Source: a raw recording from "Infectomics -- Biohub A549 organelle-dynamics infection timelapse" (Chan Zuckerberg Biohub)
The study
An archive of live A549 human lung adenocarcinoma cells carrying fluorescent organelle reporters, imaged in 3D over time on the Mantis label-free and light-sheet microscope, uninfected or infected with Zika or dengue virus, to record organelle dynamics during infection.

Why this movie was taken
It is one of 12 dengue fields (MOI 5; wells B2 and C4) with this marker, alongside 12 uninfected fields; this one is from well C4. It was not selected for what it shows and may be uneventful. Top panel: fluorescence, green = TOMM20 (mitochondria), magenta = mCherry viral infection sensor. From general knowledge, not the record, such flavivirus sensors are anchored in the endoplasmic reticulum and move into the nucleus once cut by the viral protease. Bottom panel: label-free phase of the same field, one plane. 33 frames, 28.3 min apart, from 3.5 to 18.58 h after infection (taking the archive's time as the first frame); 0.178 µm per pixel. Fluorescence is a projection that may not span the whole cell depth, shown at gamma 0.7 with fixed contrast; the brightest parts can saturate. Bleaching, drift and focus are uncorrected. Fields of one well may overlap.

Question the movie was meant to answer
Do the sensor's distribution, the mitochondria and the cells' shape change over these hours after dengue virus addition, and if so when and in which cells?

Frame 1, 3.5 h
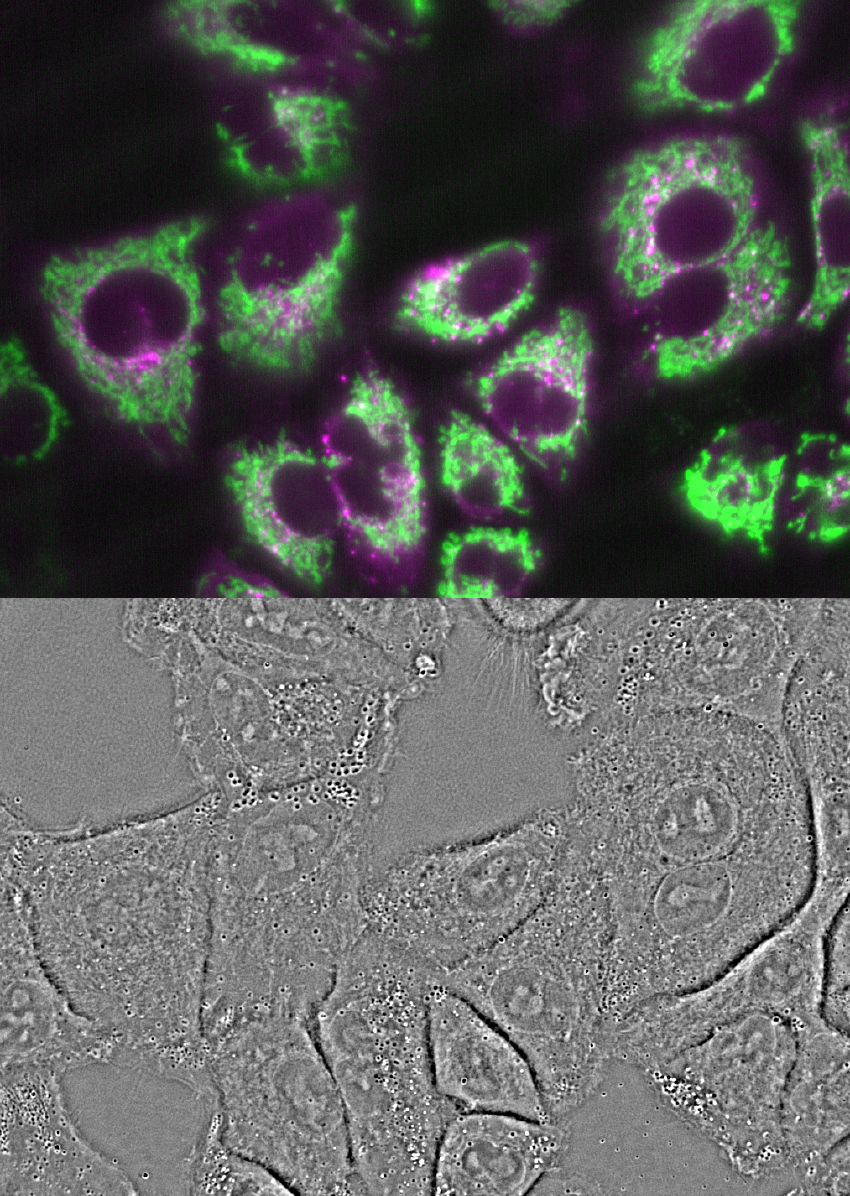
These A549 cells form a patchy epithelial sheet, spread flat and joined to neighbours, with cell-free gaps. TOMM20, a receptor of the protein-import machinery in the outer mitochondrial membrane, marks a dense network of threads and short rods packed around each nucleus and thinning toward the edges. A few small cells near the lower edge and lower right have brighter, coarser mitochondria, so the population already varies.

Dengue virus is known to enter by endocytosis and translate its genome at the ER, where the NS2B-NS3 protease cuts the viral polyprotein. That protease should also free the sensor's mCherry to enter the nucleus, so a nuclear rise would report viral translation. In other A549 work the dengue protease also cuts mitofusins and impairs mitochondrial fusion by 24 h [PMC4696832], which TOMM20 could reveal here.

At 3.5 h no cell stands out as clearly infected. The sensor sits in perinuclear puncta and patches, probably Golgi or lysosomal pools as well as ER, with a faint diffuse signal in most nuclei. Uninfected cells of the same line carry the same faint nuclear signal, so it is baseline, and only a rise above it counts. Phase shows smooth nuclei with distinct nucleoli, some granule-rich cytoplasm, and two nuclei within what looks like one large binucleate cell. At the top edge one cell, cut by the frame, is a sphere held by radial retraction fibres, probably in mitosis. The other cells look well attached, consistent with infection being early or absent.

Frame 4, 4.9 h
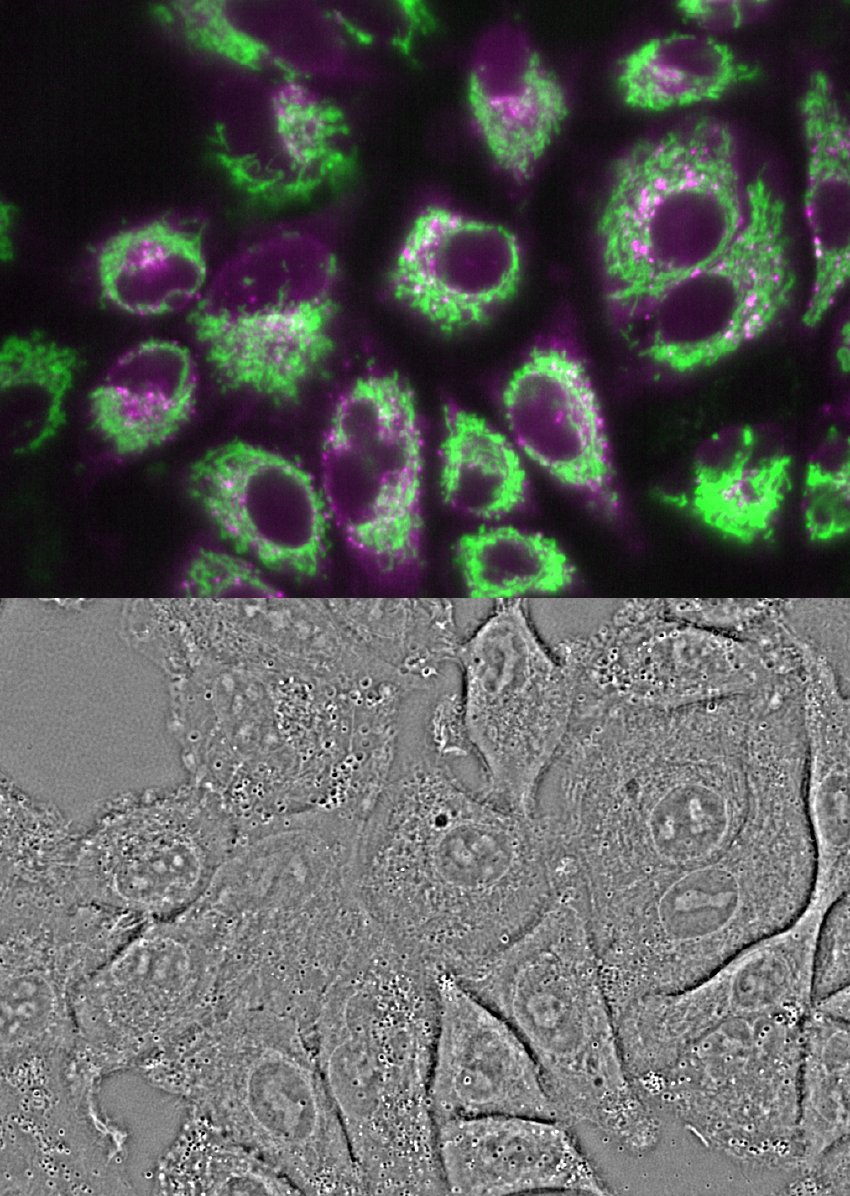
Within an hour and a half the sheet is still proliferating, and division, rather than a recognisable viral effect, drives the largest changes. The large cell at the left was flat at 3.5 h, rounded up by 4.0 h and had become two cells by 4.4 h; by 4.9 h both daughters have spread, with distinct nuclei and nucleoli. A cell near the upper right also rounded and reflattened, probably dividing with its sister at the field edge. The mitotic sphere at the top edge probably divided as well: by 4.0 h a raised cell hangs from its position into the central gap, and by 4.9 h it is flattening with a nucleus and nucleoli, as a daughter would.

In the left cell, the sensor's juxtanuclear patch scattered into puncta at rounding, then gathered into clusters beside each daughter nucleus. This fits mitotic Golgi dispersal and reassembly, though the compartment is unproven. TOMM20 looked more punctate in the rounded cell, partly perhaps because of its height, and the daughters inherited perinuclear networks.

Spreading neighbours and the new cell from the top edge have largely filled the central gap. Nuclear sensor shows no clear rise in any cell, so viral protease activity remains undetected.

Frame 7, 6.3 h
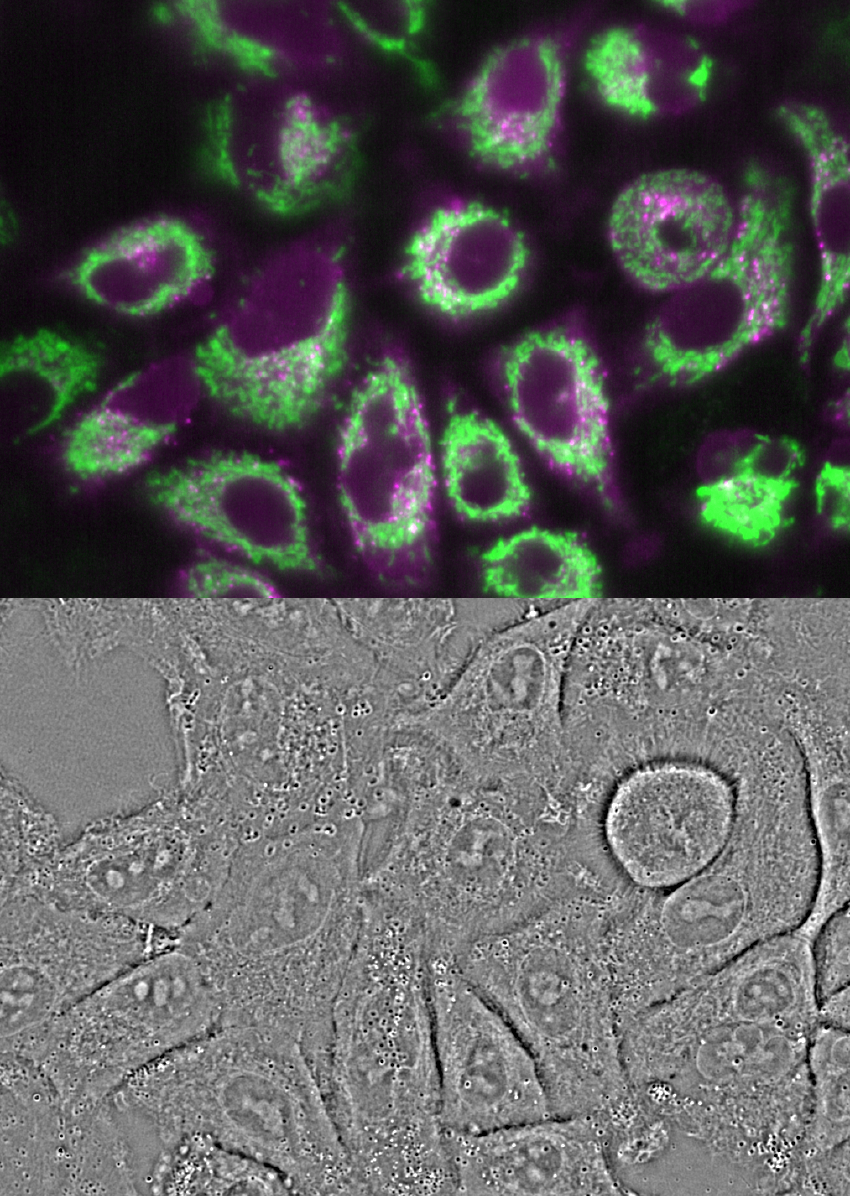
A second division begins: the upper of the two nuclei in the large flat pair at the upper right belonged to a cell that was still spread, with clear nucleoli, at 5.9 h, and is a raised sphere by 6.3 h. Loss of nuclear outline and nucleoli fits nuclear envelope breakdown, and fine radial streaks around it are probably retraction fibres. TOMM20 now marks short pieces throughout the cytoplasm around a small central void, probably the chromosomes and spindle. Fission drives such fragmentation in other mitoses, though rounding also exaggerates it. Sensor puncta remain partly clustered near the centre.

The other nucleus stays in interphase in flat cytoplasm, so the pair I called one binucleate cell is more likely two tightly apposed cells.

Elsewhere mitochondria only reposition: they gather to one side of the nucleus in the lower left daughter, and split into two masses in the cell near the top right. The recently divided cell near the top centre now has the most sensor-rich nucleus, about 40% above its own level at 5.4 h, while the others stay flat. Its nucleus is small and newly formed, with bright puncta beside it, so this is not yet secure evidence of viral protease activity.

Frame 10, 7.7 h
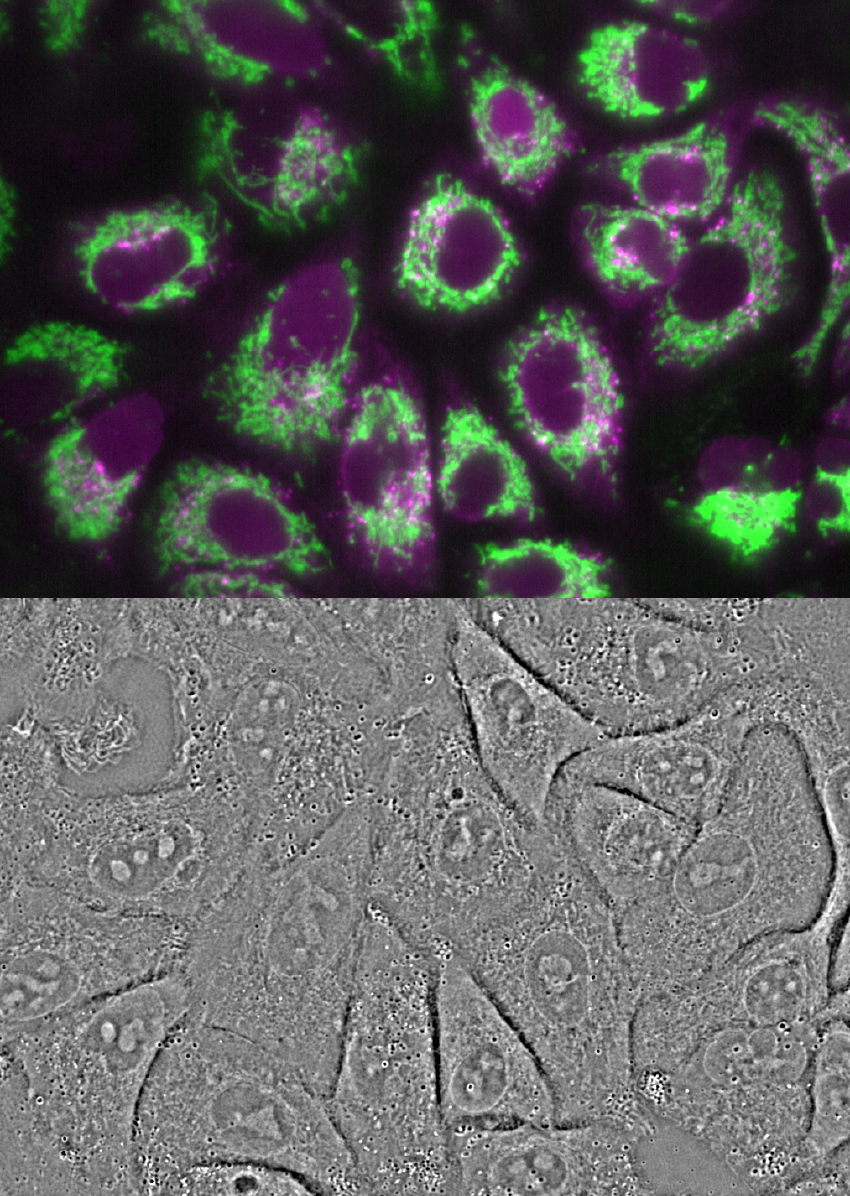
The dividing cell at the upper right completes mitosis and returns to interphase within about an hour. It has split into two raised daughters by 6.8 h, which are flattening with reformed nuclei by 7.3 h and have clear nucleoli by 7.7 h. TOMM20 goes from short, scattered pieces to threads around each nucleus, probably through renewed fusion as well as spreading. Sensor puncta gather beside each daughter nucleus, repeating the earlier division. The adjacent nucleus stays intact throughout, supporting two separate cells.

The top centre cell, just to their upper left, narrows sharply by 6.8 h, then re-spreads partly but stays compact. Its nuclear mCherry has roughly doubled since 5.4 h and is about twice that of most neighbours, above anything seen in uninfected cells. This is probably the first protease-released mCherry, although a thicker, less spread nucleus could add to it.

The upper daughter of the left cell carries a round body beside its nucleus, outlined in phase and filled with diffuse mCherry from about 6.3 h. It is probably a micronucleus formed around a chromosome left behind in the division near 4.4 h.

Neighbours push ruffled, granular margins into the upper left gap, while mitochondria in the bright lower right cell gather more tightly on one side of its nuclear region.

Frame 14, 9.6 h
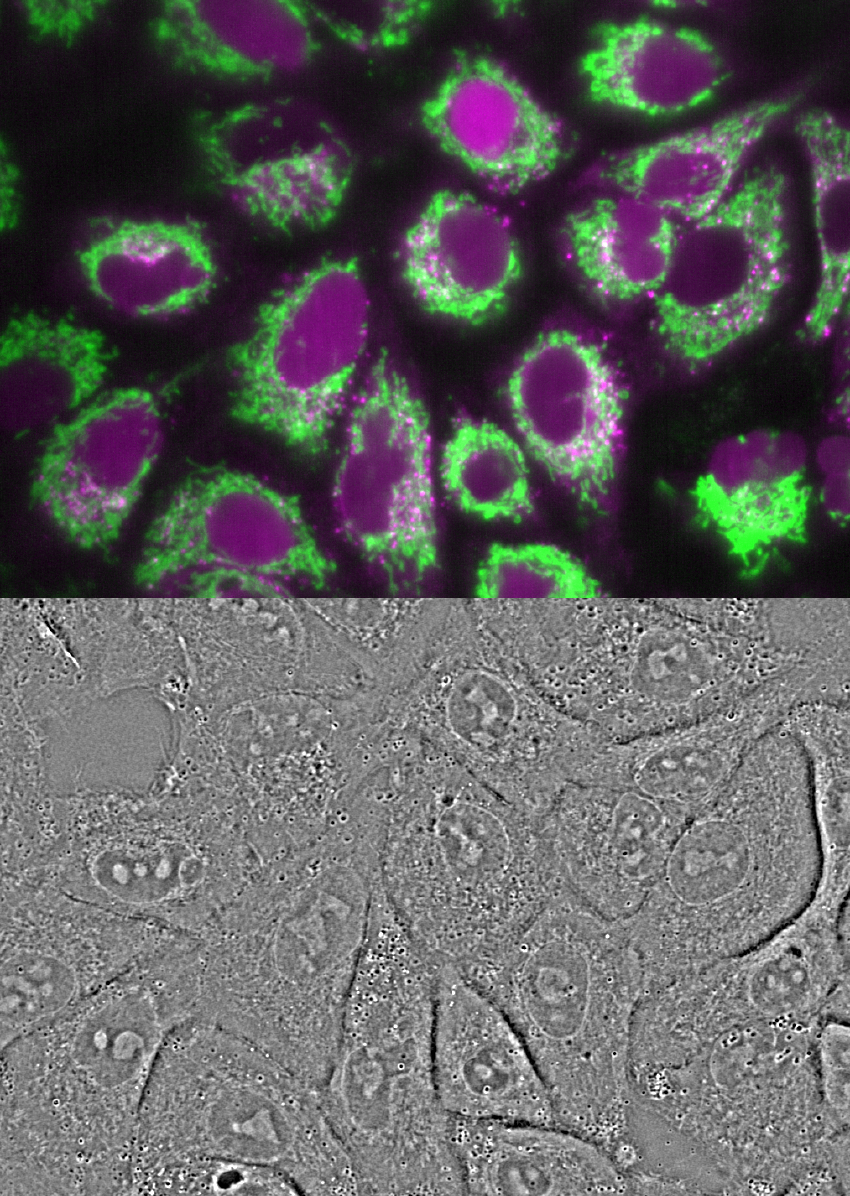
The top centre cell gives the strongest sign so far of viral protease activity, and the rest of the sheet is beginning to follow. Its diffuse nuclear mCherry has climbed without a break since about 6 h and by 9.6 h is about four times its 5.4 h level. Meanwhile the compact cell spreads flat and its nucleus becomes larger and rounder in phase, so a thick nucleus cannot explain the rise. NS2B-NS3 is probably freeing mCherry faster than it is lost. Uninfected nuclei stay at baseline over these hours, which argues against nonviral cleavage. Its mitochondria still form a perinuclear network with no obvious fragmentation, and the cell stays attached, so any translation precedes gross damage.

Between about 8 and 9.6 h most other nuclei turn upward within an hour or so of each other, most clearly the large oval one left of centre and the broad cell near the lower edge. A similar ER-anchored dengue reporter in U2OS cells also began to translocate at about 8 h [PMC9640912]. The big flat cell beside the recent daughters has barely moved and the upper left cell not at all, which argues against a uniform optical change.

The daughters diverge in shape: the upper elongates, while the lower's nucleus bends around a pocket of mitochondria and sensor puncta. In the small triangular cell below centre, mitochondria draw into a tight perinuclear ring while its nuclear sensor rises only modestly.

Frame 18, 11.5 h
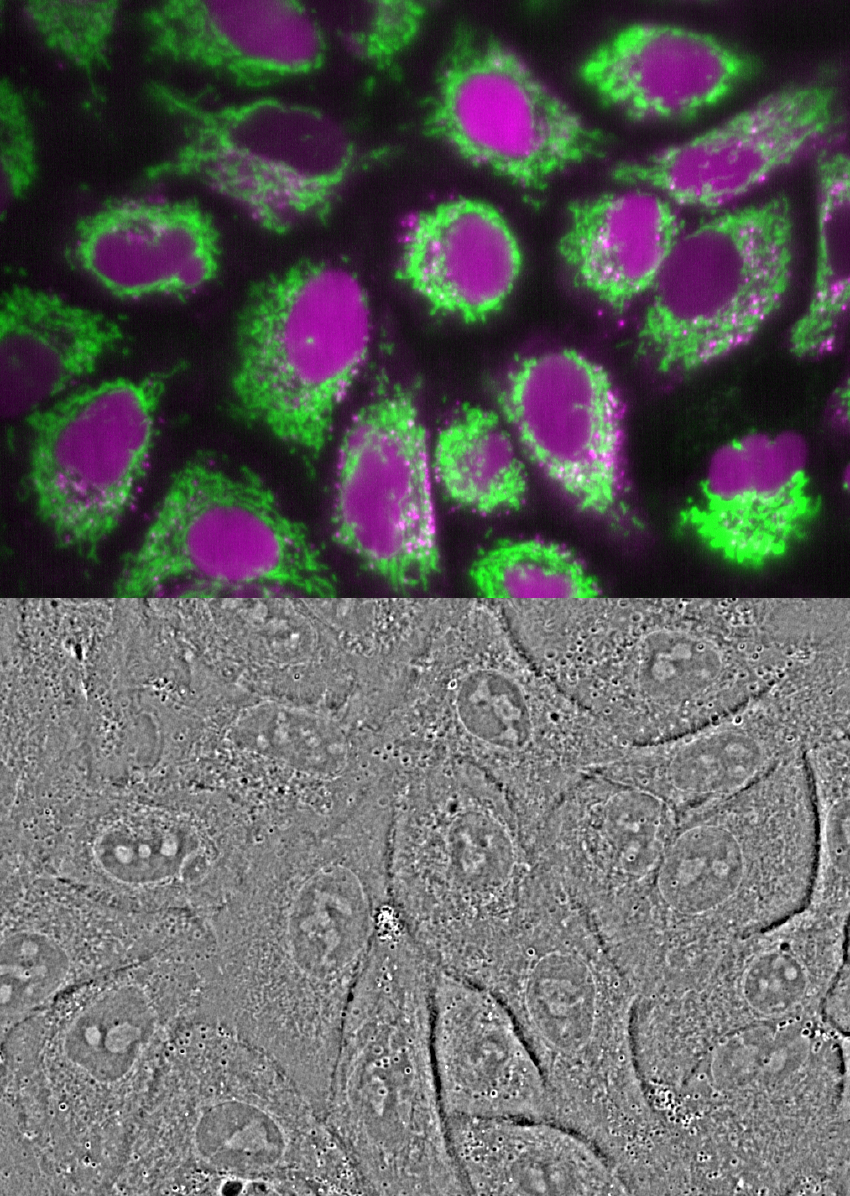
Viral protease activity is probably now under way in nearly every cell of the sheet, in near synchrony rather than spreading from cell to cell. The top centre nucleus stays the most mCherry-rich but levels off. The large oval nucleus left of centre, the lower daughter and the central round cell climb together to similar levels, followed by the broad cell, the elongated cell, the top right cell and the teardrop cell. The big flat cell beside the daughters has doubled but remains among the lowest, and the upper left cell stays near baseline. At MOI 5 most cells should be infected at once, so differences in rate could come from virus dose, reporter level or cell state. Uninfected fields show no such rise, so reporter accumulation alone does not explain it.

The sensor outside the nucleus begins to dim as the nuclei fill, which uninfected cells do not show. This is what release of an existing anchored pool predicts.

Mitochondria remain perinuclear networks in cells with high nuclear sensor, without consistent fragmentation. The triangular cell's tight ring opens and its mitochondria spread over the nucleus, so that ring was transient rearrangement, not lasting collapse. The lower daughter's bent nucleus becomes oval.

Neighbours spread to close the upper left gap by about 11 h, so adhesion and motility persist despite the probable protease activity.

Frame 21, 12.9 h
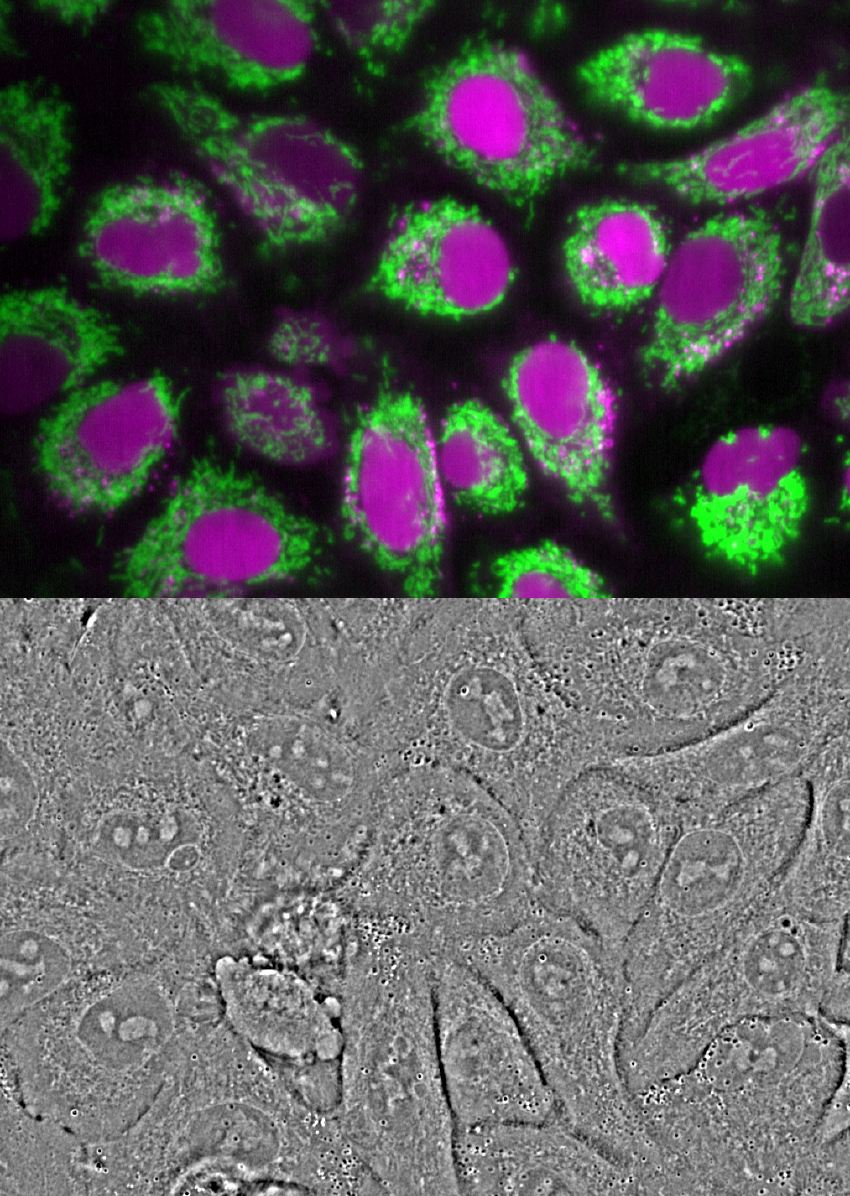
The large oval cell left of centre, one of those with a clear sensor rise, divides. At 12.0 h it is flat with a mCherry-rich nucleus. By 12.5 h its nuclear signal has fallen sharply, diffuse mCherry fills its cytoplasm, and its nuclear outline and nucleoli fade in phase while its mitochondria stay spread. This fits mitotic envelope breakdown in a cell that has not yet rounded. By 12.9 h two separate raised bodies with blebbing surfaces lie in its place, each with short mitochondrial pieces and diffuse mCherry, so anaphase has passed within one 28-minute interval. Vigorous blebbing like this is common around cytokinesis. Apoptosis could look similar at this moment, but two bodies that both keep mitochondria and sensor favour division.

The loss of nuclear mCherry here reports an open envelope, not falling protease activity.

Elsewhere the sensor keeps rising. The lower daughter has caught up with the top centre cell, and the teardrop cell right of the small triangular cell climbs fast. The upper left cell only now starts to rise, so it lags the sheet by several hours. Mitochondria in these high-sensor interphase cells remain networks.

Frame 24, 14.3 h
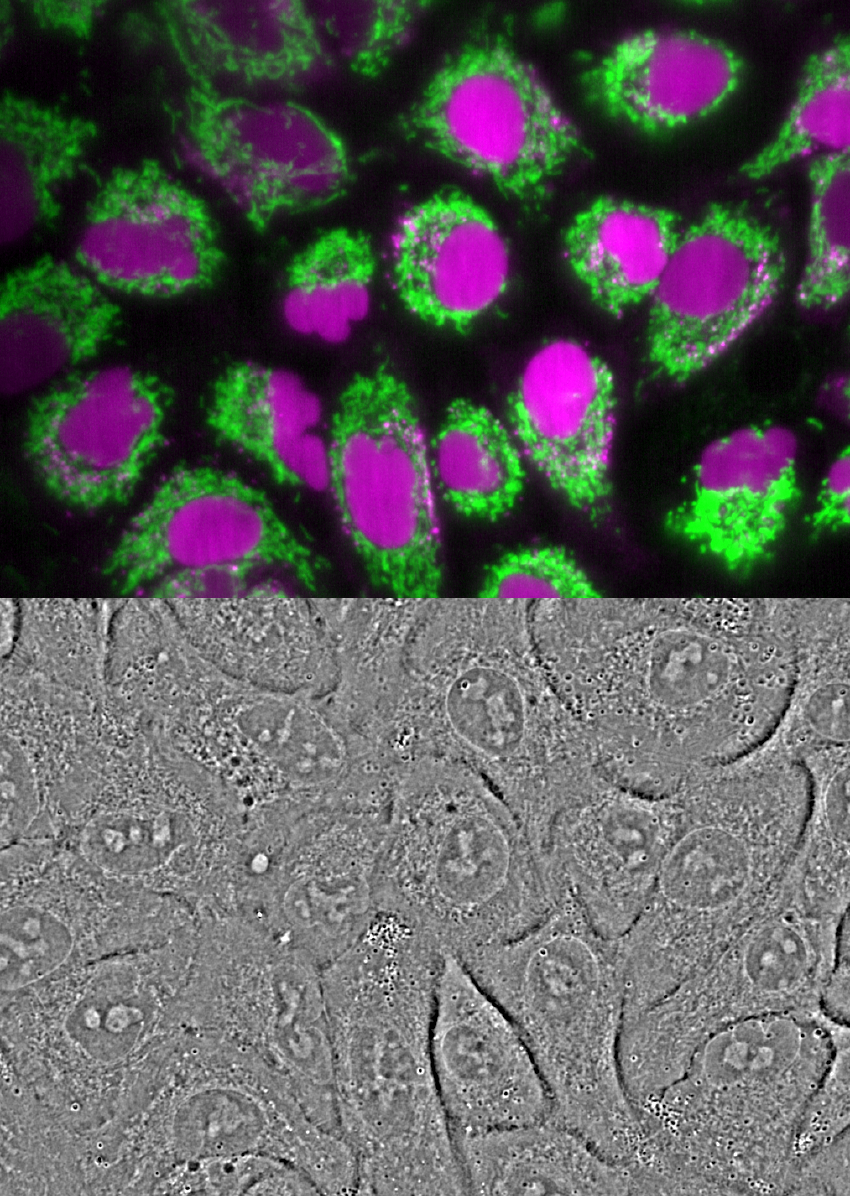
The large oval cell left of centre completes its division. By 13.4 h both daughters are spreading with nuclei, and by 14.3 h they are flat, with nucleoli and networked mitochondria gathered to one side of each nucleus. The mCherry that filled the cytoplasm at 12.5 h was probably re-imported as the envelopes reformed. That return needs no new cleavage, so it cannot date protease activity in the daughters. Both nuclei become lobed by 14.3 h, perhaps from uneven chromosome segregation or envelope reassembly; whether infection contributes is unknown.

Meanwhile the teardrop cell right of the small triangular cell raises its nuclear mCherry steadily, without dividing, and passes the top centre cell, while the big flat cell at the right also keeps climbing. The upper left cell, a late starter, is now clearly above baseline. Two cells at the left edge still have nuclei no brighter than uninfected ones, so a few cells may be uninfected or much slower. Outside the nuclei the sensor has dimmed to roughly half its early level, as expected if the anchored pool is being used up. Mitochondria in these high-sensor cells remain perinuclear networks.

